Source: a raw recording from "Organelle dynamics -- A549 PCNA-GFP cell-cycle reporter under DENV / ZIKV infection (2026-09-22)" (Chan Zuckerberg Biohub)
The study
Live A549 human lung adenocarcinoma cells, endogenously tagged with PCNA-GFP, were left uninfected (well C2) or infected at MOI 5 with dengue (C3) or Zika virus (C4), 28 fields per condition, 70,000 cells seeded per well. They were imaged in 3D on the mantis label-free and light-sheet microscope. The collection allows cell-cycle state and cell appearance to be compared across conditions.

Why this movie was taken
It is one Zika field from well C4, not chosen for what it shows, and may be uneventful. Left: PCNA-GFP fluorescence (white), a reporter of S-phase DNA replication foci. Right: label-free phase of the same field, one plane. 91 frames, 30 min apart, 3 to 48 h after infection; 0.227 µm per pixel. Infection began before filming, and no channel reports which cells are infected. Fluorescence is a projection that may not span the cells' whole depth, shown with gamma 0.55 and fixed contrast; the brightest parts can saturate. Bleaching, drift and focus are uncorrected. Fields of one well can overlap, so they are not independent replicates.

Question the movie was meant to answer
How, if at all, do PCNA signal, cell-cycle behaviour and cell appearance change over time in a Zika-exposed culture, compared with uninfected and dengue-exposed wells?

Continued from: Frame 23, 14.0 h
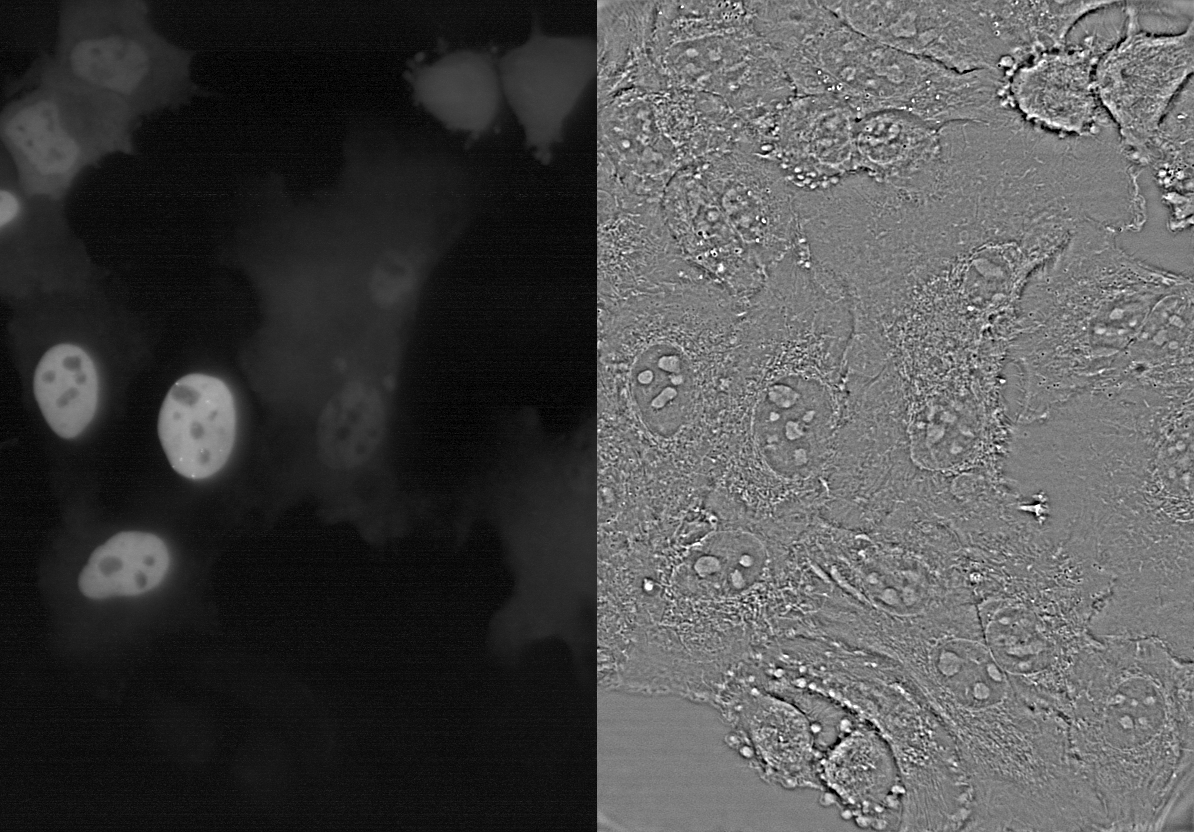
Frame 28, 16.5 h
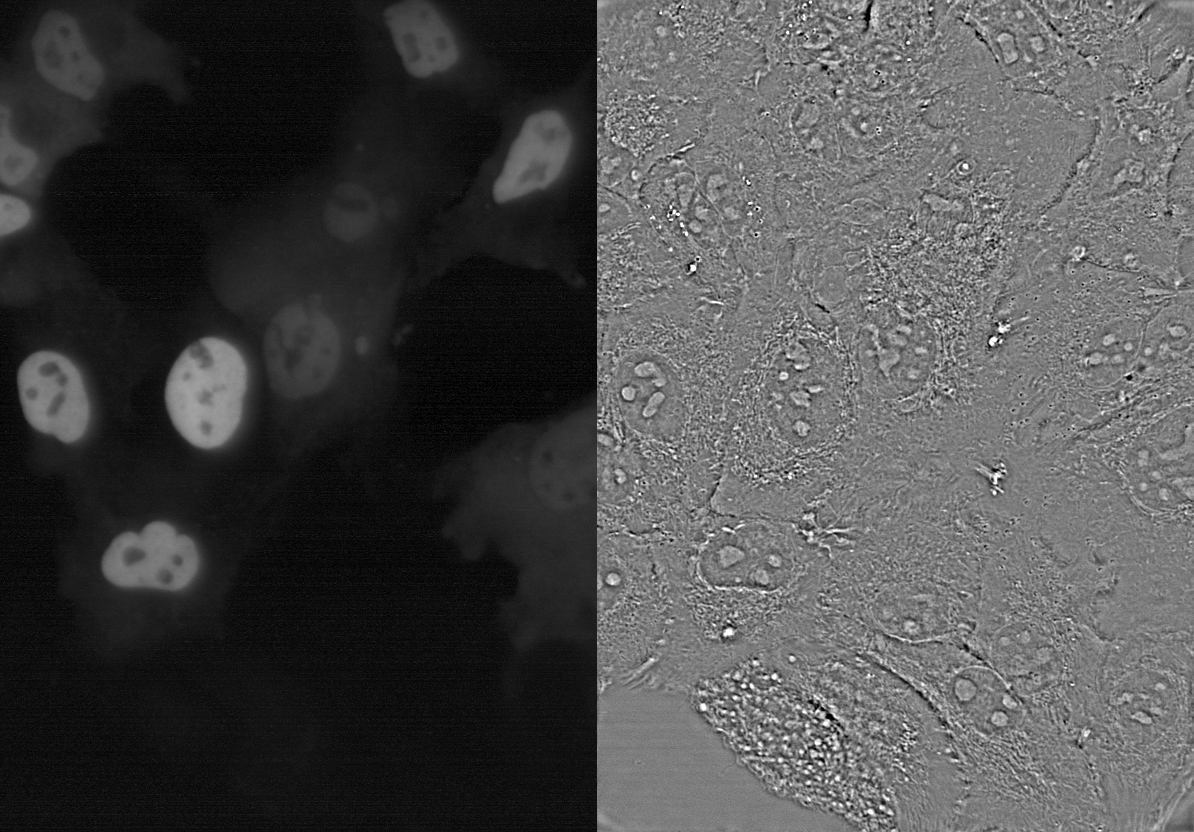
The dividing cells complete mitotic exit, while the giant cell's products show the cost of its irregular division. The elongated cell's daughters rebuild PCNA-positive nuclei by 14.5 h, then spread, with smooth nuclei that place them in early G1. In the giant cell's respread lobe, small PCNA-positive bodies lie beside its two unequal nuclei. They are probably micronuclei, formed around lagging chromosomes. The main nuclei become clearer against the cytoplasm, consistent with gradual PCNA re-import, and another lobe now shows its own large, dim nucleus.

The small nucleus keeps a few late PCNA specks until 15.0 h, so its S phase ended slightly later than I said; it is now in G2. A weakly labelled cell rounds by 15.0 h and is two daughters by 15.5 h.

The lower smooth nucleus becomes deeply lobed without replicating. Cytoskeletal forces, or perinuclear membrane remodelling by Zika, could cause this. The dividers by the free edge respread by 14.5 h, leaving a heavily granular region whose cause remains unclear.

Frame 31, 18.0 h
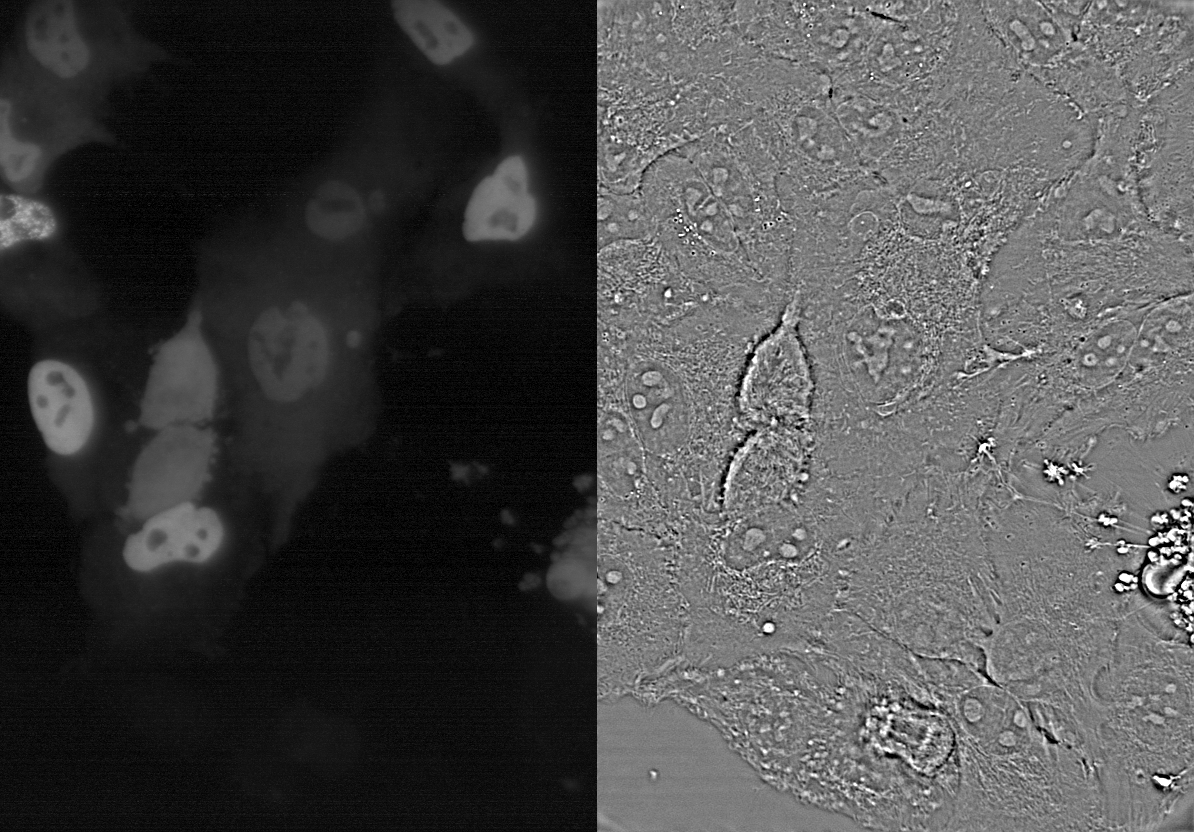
The small nucleus's cell completes the cycle it was replicating for: about two hours after its last foci, its envelope opens by 17.0 h and PCNA-GFP floods the cell. At 17.5 h, a band that excludes PCNA crosses the rounded cell, probably the metaphase plate, and by 18.0 h two daughters are separating. Nothing delayed this cell visibly.

The giant cell's outlying lobe, in contrast, collapses abruptly. Its nucleus and spread cytoplasm persist at 17.5 h; by 18.0 h it is a cluster of blebs and fragments, some still PCNA-positive. This fits apoptosis, possibly triggered by uneven chromosome inheritance, though Zika could contribute. The binucleate lobe survives with its micronuclei.

A smooth nucleus at the field edge appears to gain replication foci by 17.0 h, although a neighbour could have moved in. The two long-smooth nuclei still do not replicate. The heavily granular region spreads and its granules disperse, arguing against imminent death there; a cell beside it rounds, perhaps for mitosis.

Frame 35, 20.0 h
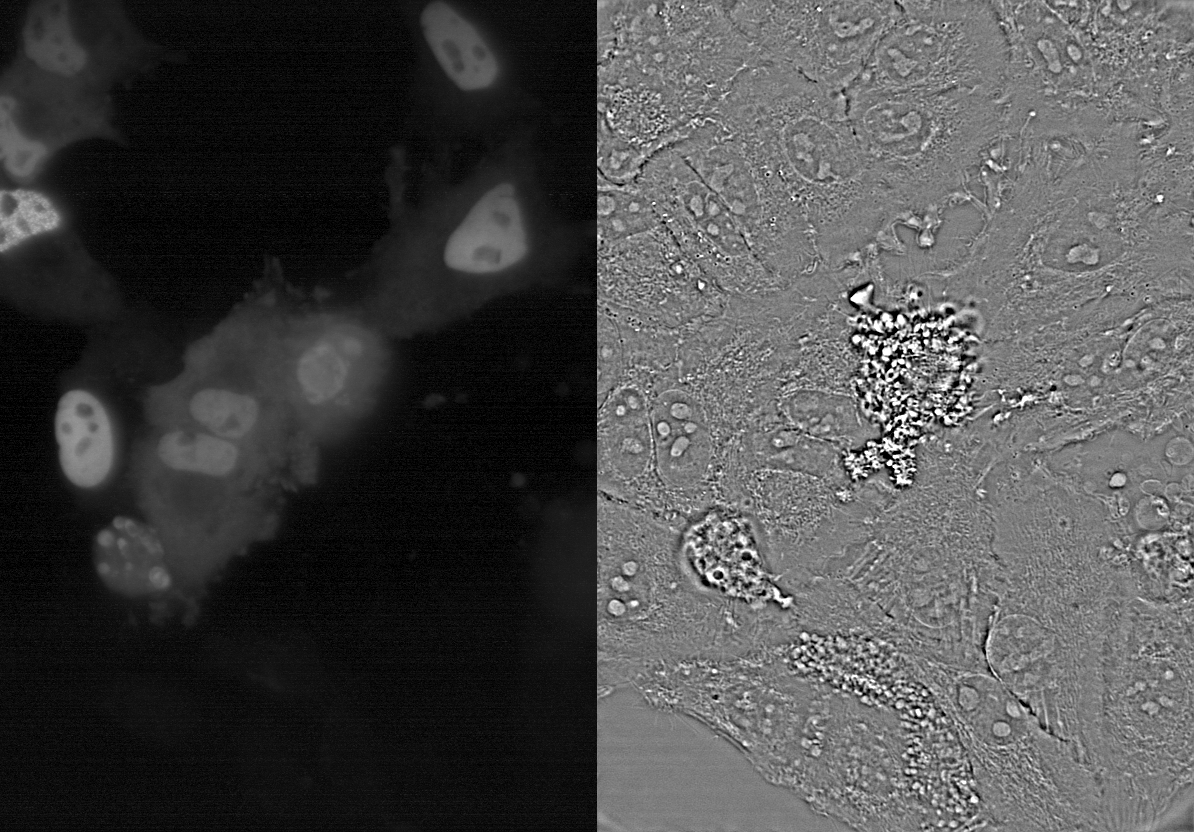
Cell death now spreads to two more cells, while fresh divisions proceed beside them. The lobed, never-replicating cell keeps a smooth nucleus at 18.5 h. By 19.0 h it contracts, blebs and has a crumpled, brighter nucleus, and by 19.5 h PCNA-GFP sits in several bright bodies within a dim, rounded cell. This sequence strongly suggests apoptosis, with caspases probably driving the collapse. Its earlier lobing may have been an early sign, but Zika, contact or prior damage could explain it.

The giant cell's binucleate lobe follows: it retracts sharply by 19.5 h and is a heavily blebbing mass by 20.0 h, with at least one compacted nucleus. Abnormal chromosome inheritance remains a plausible cause, with Zika possibly contributing. The first dead lobe's fragments swell and lose PCNA signal, as in late membrane failure.

The new daughters rebuild nuclei from 18.5 h, gain PCNA and spread, placing them in early G1. The rounded cell by the granular region respreads within half an hour as a coarsely vesicular crescent. The cell that divided there at 14.0 h respread with the same vesicles, so this one probably divided too, although no daughter nuclei are clear yet.

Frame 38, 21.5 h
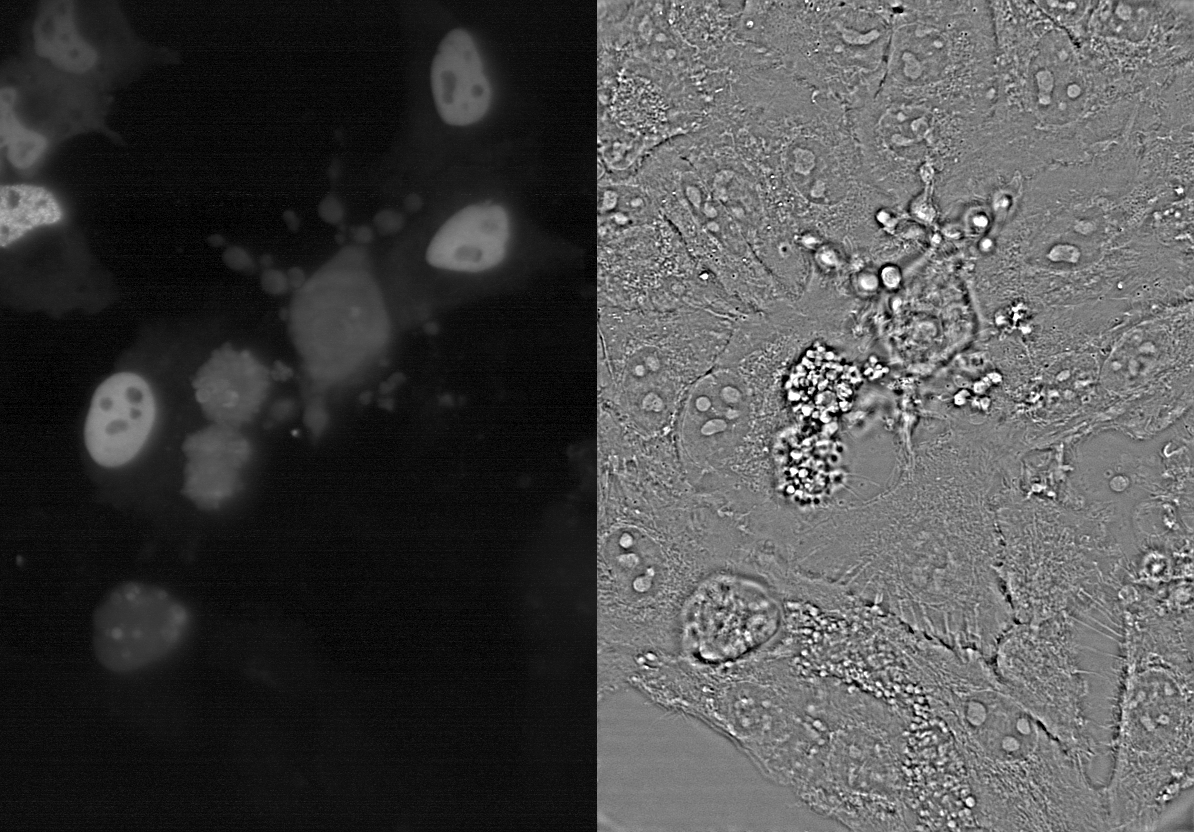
Death now claims both daughters of the 18.0 h division, so their normal mitotic exit did not secure survival. At 20.0 h the two sister nuclei, side by side since they reformed, sit in a spread sheet of cytoplasm. The sheet contracts and blebs by 20.5 h, and by 21.5 h two separate rounded masses remain with no clear nuclei, which fits apoptosis driven by actomyosin contraction. Near-synchronous death could reflect damage inherited from the mother, Zika, or the dying neighbour.

The giant cell's blebbing mass, which has drawn away from the pair, passes into a later stage: its nucleus crumples, then PCNA becomes diffuse in a smoother, swollen body by 21.5 h, suggesting nuclear breakdown and failing volume control. The earlier lobed cell also swells and dims.

The edge nucleus keeps its foci, confirming S phase, while nearby smooth nuclei stay intact. Near the free edge, a weakly labelled cell probably divides: at 21.0 h it draws in on retraction fibres, its nucleus and nucleoli replaced by chromosome-like bands, and by 21.5 h it has respread. Division and death therefore run side by side.

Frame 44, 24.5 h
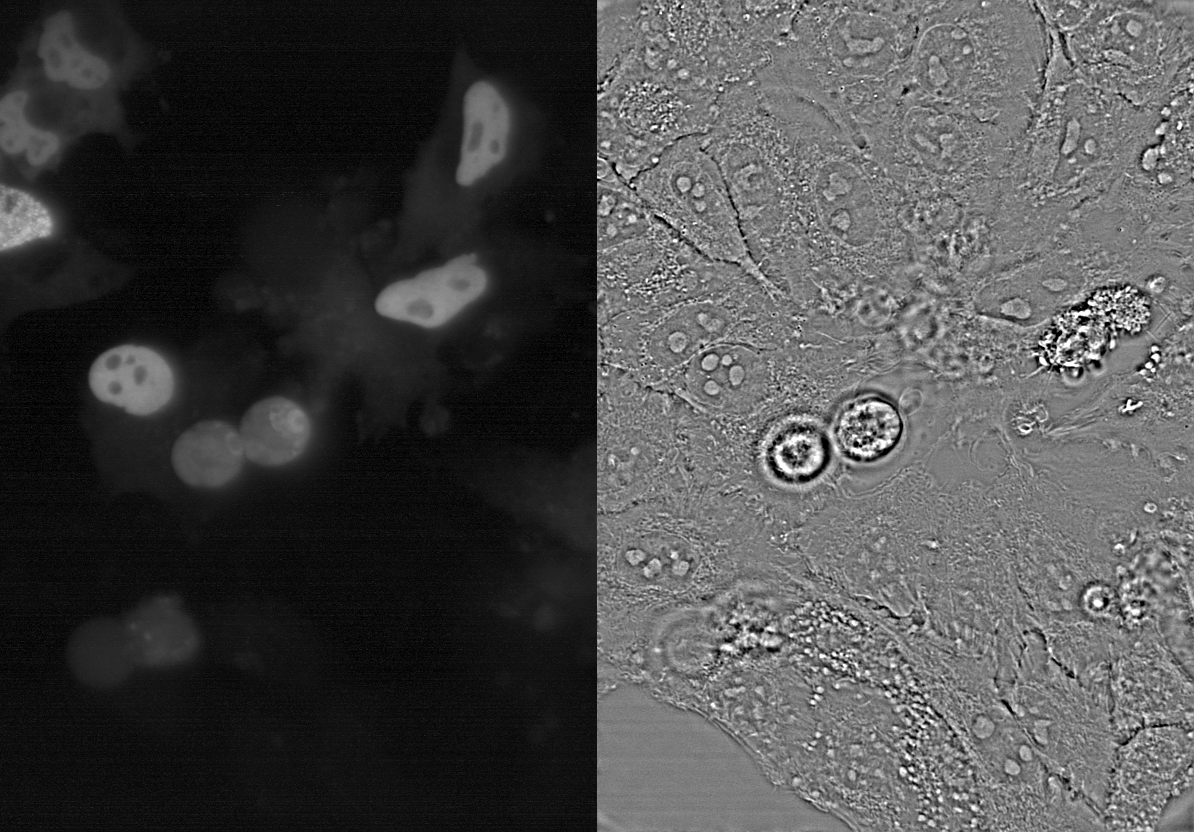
The culture goes on dividing while its dying cells move from blebbing toward swelling and leakage. Near the free edge, a weakly labelled cell draws in on retraction fibres at 22.5 h with a chromosome-like bar inside, and a furrow separates two daughters at 23.0 h. A second cell, at the field edge, shows a metaphase-like bar at 23.5 h and is two daughters at 24.0 h. Neither lingers in mitosis, so no mitotic block is evident in these cells, whose infection status is unknown.

The blebbing sister pair becomes two smooth spheres by 23.0 h, probably as energy runs out and the actomyosin cortex stops contracting. Both still hold PCNA-GFP at 24.5 h, so major leakage is unlikely. The giant cell's mass instead expands, loses sharp phase contrast around 23.0 h and spreads into ragged remnants, consistent with secondary necrosis. The earlier lobed cell pushes out one large, dim bubble from 22.0 h.

A weakly labelled cell near the smooth nuclei breaks into blebs at 22.0 h and compacts by 24.5 h, suggesting apoptosis outside the giant cell's known lineage; inherited chromosome damage alone is therefore a weaker explanation. The edge nucleus keeps its S-phase foci.

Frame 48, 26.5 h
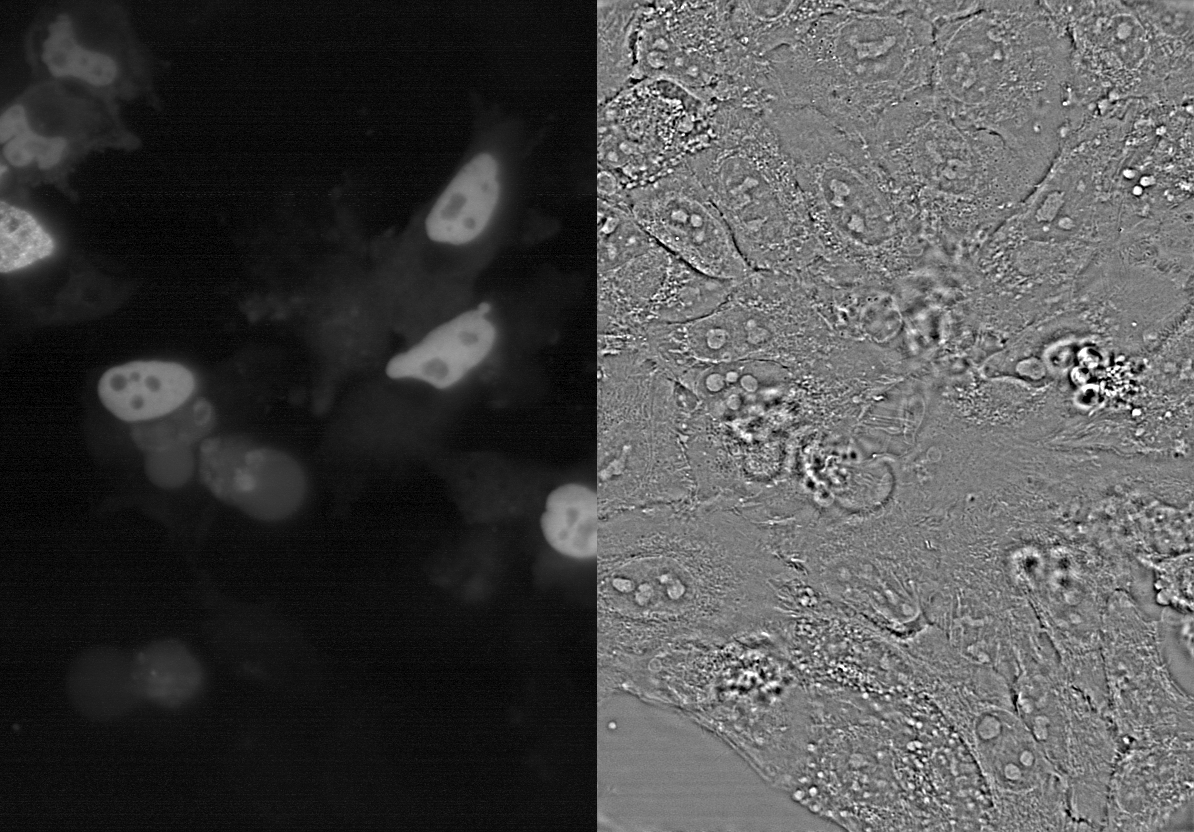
The dying pair now passes from intact spheres toward secondary necrosis, one cell slightly ahead of the other. The first loses its sharp phase rim by 25.0 h and the second by 25.5 h; each then becomes a granular remnant with a smooth bubble. Membrane probably detaches from the failed cortex as water enters, much as in the earlier lobed cell. PCNA-GFP fills the bubbles but dims, so dilution or partial leakage is likely, without complete emptying.

The lower of the two adjacent smooth nuclei develops a small PCNA-positive bud at its pointed end, distinct by 25.5 h. This is probably a nuclear bleb through weakened lamina; sustained nuclear PCNA argues against lasting envelope rupture. Another smooth nucleus migrates in from the edge.

The edge S-phase nucleus still has foci, over nine hours after they were first seen. Beside it, a cell becomes densely granular and sharply bordered by 26.5 h, suggesting retraction, though its infection status is unknown.

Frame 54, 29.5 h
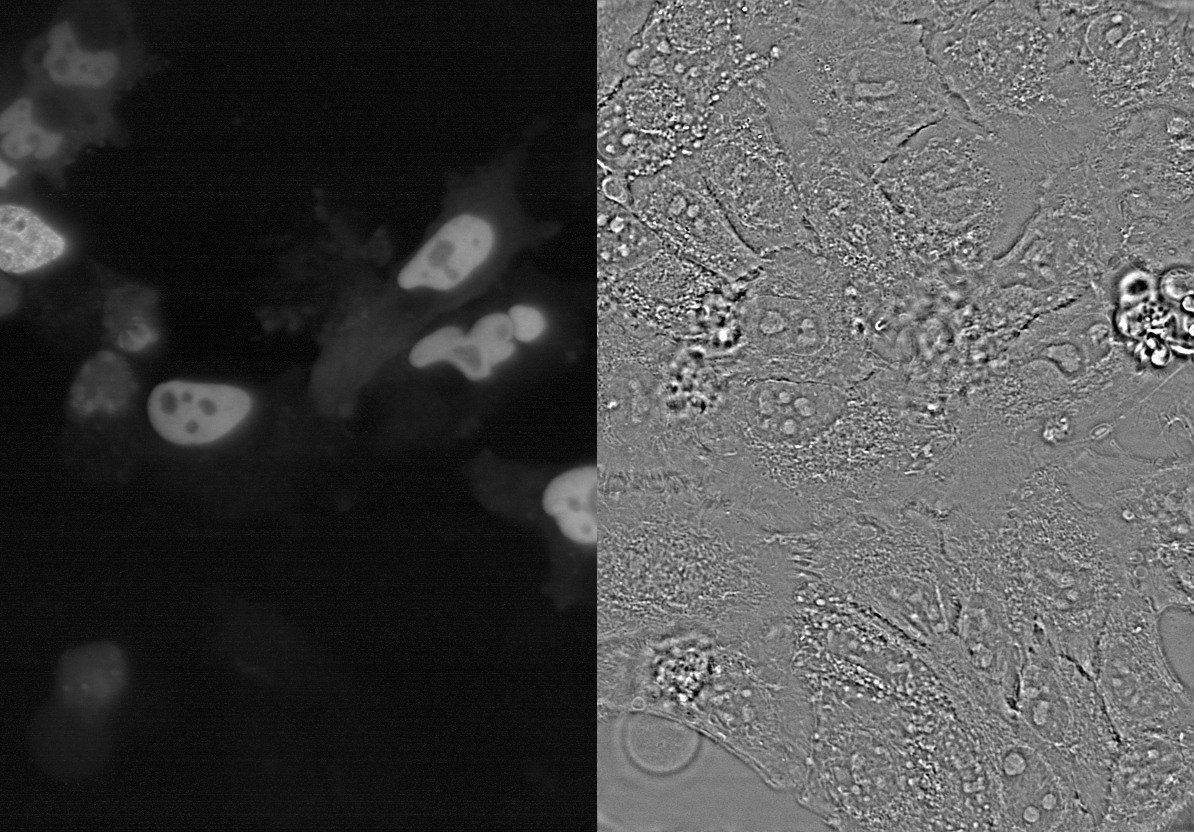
The bud on the lower of the two adjacent smooth nuclei grows into a true nuclear herniation. It is still small at 27.5 h, becomes round by 28.0 h and keeps enlarging to 29.5 h, while the nucleus behind it pinches into lobes. A local lamina defect under cytoskeletal pressure probably lets nucleoplasm flow outward. The bleb stays bright with PCNA-GFP, so its membrane has not ruptured lastingly. Earlier in this movie, another lobed nucleus preceded apoptosis, but this cell has not collapsed.

The dead pair's bubbles dim between 27.5 and 29.0 h and only one faint bubble remains at 29.5 h beside dim, granular remnants; membrane leakage has probably released much of their soluble PCNA. The neighbouring smooth nucleus moves past them, so its living cell is probably migrating over the vacated space. The compacted weakly labelled cell swells into large blebs by 29.5 h.

The edge nucleus remains in S phase, with PCNA now outlining its rim and nucleoli, suggesting mid-S heterochromatin replication. Its foci have lasted over 12 hours. That is long, but a lobed nucleus in an uninfected well of this experiment also appeared to keep foci for about 11.5 h, so duration alone does not show a viral effect.

